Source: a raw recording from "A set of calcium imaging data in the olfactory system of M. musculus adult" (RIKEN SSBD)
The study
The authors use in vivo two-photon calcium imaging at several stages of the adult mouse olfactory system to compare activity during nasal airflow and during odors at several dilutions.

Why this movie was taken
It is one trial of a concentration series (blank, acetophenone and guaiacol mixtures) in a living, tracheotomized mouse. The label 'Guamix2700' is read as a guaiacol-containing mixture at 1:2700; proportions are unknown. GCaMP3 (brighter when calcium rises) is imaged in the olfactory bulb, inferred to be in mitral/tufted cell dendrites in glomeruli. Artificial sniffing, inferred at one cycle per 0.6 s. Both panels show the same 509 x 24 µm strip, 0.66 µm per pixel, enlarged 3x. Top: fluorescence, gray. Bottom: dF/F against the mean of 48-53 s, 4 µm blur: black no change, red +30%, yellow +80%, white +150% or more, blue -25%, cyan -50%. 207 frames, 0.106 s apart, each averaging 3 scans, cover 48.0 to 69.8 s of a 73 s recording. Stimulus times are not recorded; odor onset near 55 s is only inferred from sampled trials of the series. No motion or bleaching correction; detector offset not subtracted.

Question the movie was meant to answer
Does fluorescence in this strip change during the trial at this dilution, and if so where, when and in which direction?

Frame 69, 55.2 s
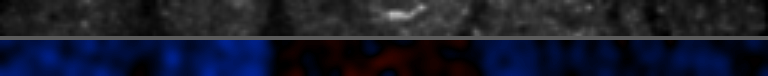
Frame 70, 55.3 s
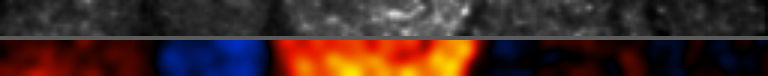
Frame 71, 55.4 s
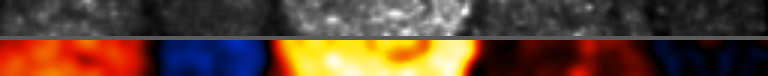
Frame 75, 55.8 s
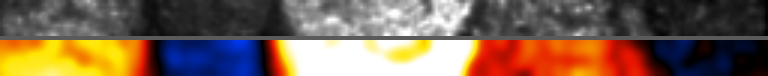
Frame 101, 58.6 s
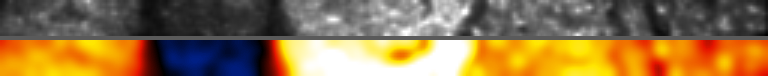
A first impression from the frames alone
The farthest tuft may stay on the pre-odor sniff clock while the other tufts move earlier, so its 'lag' may be an odor-linked phase advance of the others. Seen: the shared pre-odor peaks noted from 48.2 to 54.9 s have a period near 0.61 s. Carrying that clock forward predicts peaks near 56.1, 56.7, 57.3 and 57.9 s, then near 62.2, 62.8, 63.4, 64.0 and 64.6 s. The farthest tuft's noted peaks (56.1, 56.8, 57.3, 57.9; 62.2, 62.8, 63.4, 64.0, 64.6) fall on it. The middle and its partners peak at 55.9, 59.0, 59.5, 60.2 and 60.8 s, roughly 0.15-0.25 s early, and the adjacent tuft is early after odor (62.1, 62.6, 63.2, 63.9, 64.5). This reverses the notes' reading that the farthest is delayed. Established: stronger excitation can bring mitral/tufted activity earlier in the sniff. Inference: strongly driven glomeruli cross threshold earlier in the inhalation, while the weakly driven one keeps its airflow phase. The advance in the adjacent tuft after suppression would need another cause, such as release from inhibition. A shift in the airflow itself when the odor valve switches is a serious alternative, and period error accumulates over many cycles.

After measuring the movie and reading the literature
Far glomerulus is delayed, not on sniff clock
With the sniff rhythm measured accurately (0.599 s, not 0.61 s), the farthest glomerulus in this one strip shifts about a quarter of a cycle later in all four odor trials, while two others shift earlier and one barely shifts, so the proposed reversal is mostly a clock error.

Between odors, every glomerulus in this strip brightens once per artificial sniff, weakly in the middle one. The question was whether, during odor, the farthest keeps that rhythm while the others move earlier. It does not: this holds in 0 of 4 odor trials. The decisive test, phase against a recorded airflow, cannot be run because no trace exists.

The reader extrapolated a 0.61 s period. The blank gives 1.6697 Hz and the pre-odor windows 1.6714-1.6760 Hz, so the cycle is just under 0.60 s. About 0.011 s per cycle becomes more than 0.1 s over a dozen cycles. On a 0.61 s clock the far peaks fall within 67 ms in odor and 30 ms after; on the measured clock the same peaks are 148-184 ms and 193-229 ms late.

On that clock, during odor, the far glomerulus is late by 168 ms (95% interval 156-180), the one beyond the middle does not move (+1 ms), the near-end one is early by 80 ms and the middle by about 100 ms. After odor the adjacent, previously suppressed one is near its old phase (+18 ms), not early. The far delay repeats in 4 of 4 odor trials (+157 to +174 ms) and is small, not zero, in the blank (+24 ms). Near advance also repeats in 4 of 4; middle in 4 of 4 points but 3 of 4 intervals.

Could airflow have shifted? Absolute values carry that doubt, but glomeruli imaged together change phase relative to each other: far minus beyond goes from -5 to +160 ms, near minus beyond from +60 to -35 ms. One common shift cannot do that. Motion is below one enlarged pixel, the phase changes sharply at the glomerulus border, and injected shifts are recovered. Averaging affects all glomeruli alike. Waveform matters somewhat: trough and steepest rise of far are later by 109-152 ms, less than the peak, yet after odor all three landmarks are 185-257 ms late.

The cause is untested. Late or weak odor drive, or inhibition early in the sniff, could push far later, while strong drive pulls near and middle earlier. The nearest paper opened, PMC7378796, already reports odor-linked advance in putative mitral cells and none in tufted cells; PMC5179112 reports input-driven shifts across the cycle. What is left is far's delay and late phases lasting to the movie's end, about 8 s after odor, in one strip of one mouse.

The source paper could not be read; the record gives no results. From memory it concerns phase coding, so the delay is probably plotted there. The first notes' reading, that the far glomerulus lags, was correct.

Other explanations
1. The reader's reading (far on clock, all others advance). For: reproduced with a 0.61 s period; near and middle do advance. Against: measured period, 0 of 4 for far, 0 of 4 for beyond-middle. Probability 0.02.
2. Airflow shifts when the odor valve switches. For: no airflow trace; the blank may not switch the same valve, so each absolute value carries this doubt. Against: glomeruli imaged together change phase relative to each other, in opposite directions; right after odor the adjacent one is within +41 to -13 ms of its old phase in 4 of 4 odor trials while far is about 200 ms late. Cannot explain the differences between glomeruli. Probability it explains the pattern 0.03.
3. Indicator kinetics or waveform. For: GCaMP3 is slow; peak, trough and rise of far differ by up to about 58 ms. Against: all three landmarks are late. A one-stage filter with decay 0.1-0.5 s can add at most 73-18 ms more lag (an idealised bound that does not cover saturation or other nonlinearity). It cannot give 200 ms or more after odor. Probability it explains most of the delay 0.05; it probably biases the size.
4. Motion, light from the bright middle glomerulus, or display scaling. For: far profile correlation falls to 0.79 in acp300. Against: sub-pixel shifts, sharp border, far moves opposite to middle. Probability 0.02.

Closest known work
NEAREST: PMC7378796 (opened, passages). Putative mitral cells fire earlier during excitatory odor responses (206.7 vs 268.6 ms after inhalation onset), graded with evoked rate; putative tufted cells do not shift. Same: odor-linked advance of tens of ms in some outputs, none in others, like near/middle and beyond. Differs: single-cell whole-cell recordings; the passages read show no delayed unit and no post-odor phase. Left over: the delay of far, and late phases after odor.
PMC5179112 (opened, passages): light-evoked sensory input shifts mitral/tufted activity across the respiratory cycle; its model gives intraglomerular inhibition the main role. Differs: light, units, model.
PMC12236928 (opened, passages): later glomeruli respond more weakly and their output cells are mostly inhibited early in the response. Differs: first-sniff latency, awake.
PMC6597857 (opened, passages): artificial inhalation and two-photon imaging show diverse mitral/tufted latencies, feedforward inhibition proposed. Differs: 0.25 Hz inhalation in the passage read.
PMC3432043, PMC6325545, PMC10957668, PMC7485133 (opened, passages): general background. PMC3610170, PMC9008203: opened, no match.

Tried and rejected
Clocks of 0.61 s and 0.606 s reproduce the claim fully or partly; rejected by the measured period. Frequency 1.668-1.673 Hz, trend orders 2-6, leaving display gamma, interior regions: far delay remains. Peak, trough and rise compared: all late, unequal. AVERAGING AND EXCERPTING: 3-scan averaging delays all glomeruli and all times alike, 0.106 s sampling is far below the cycle length, and all 207 frames were used, so these could not create a difference between glomeruli; sparse stills and a rounded period did create the reader's reading. Graded advance with dilution: near -80 (1:2700), -105 (1:900), -94 and -144 ms (acetophenone 1:8100, 1:300); single trials, no claim. Adverse or uneven: beyond-middle odor intervals exclude zero in 2 of 4 (+31, +24 ms), matched by the blank (+22); adjacent is late here (+41) and early in acp300 (-43); near and middle post-odor phases are unreliable where amplitude is near zero (R 0.25-0.29). First motion script failed, redone.

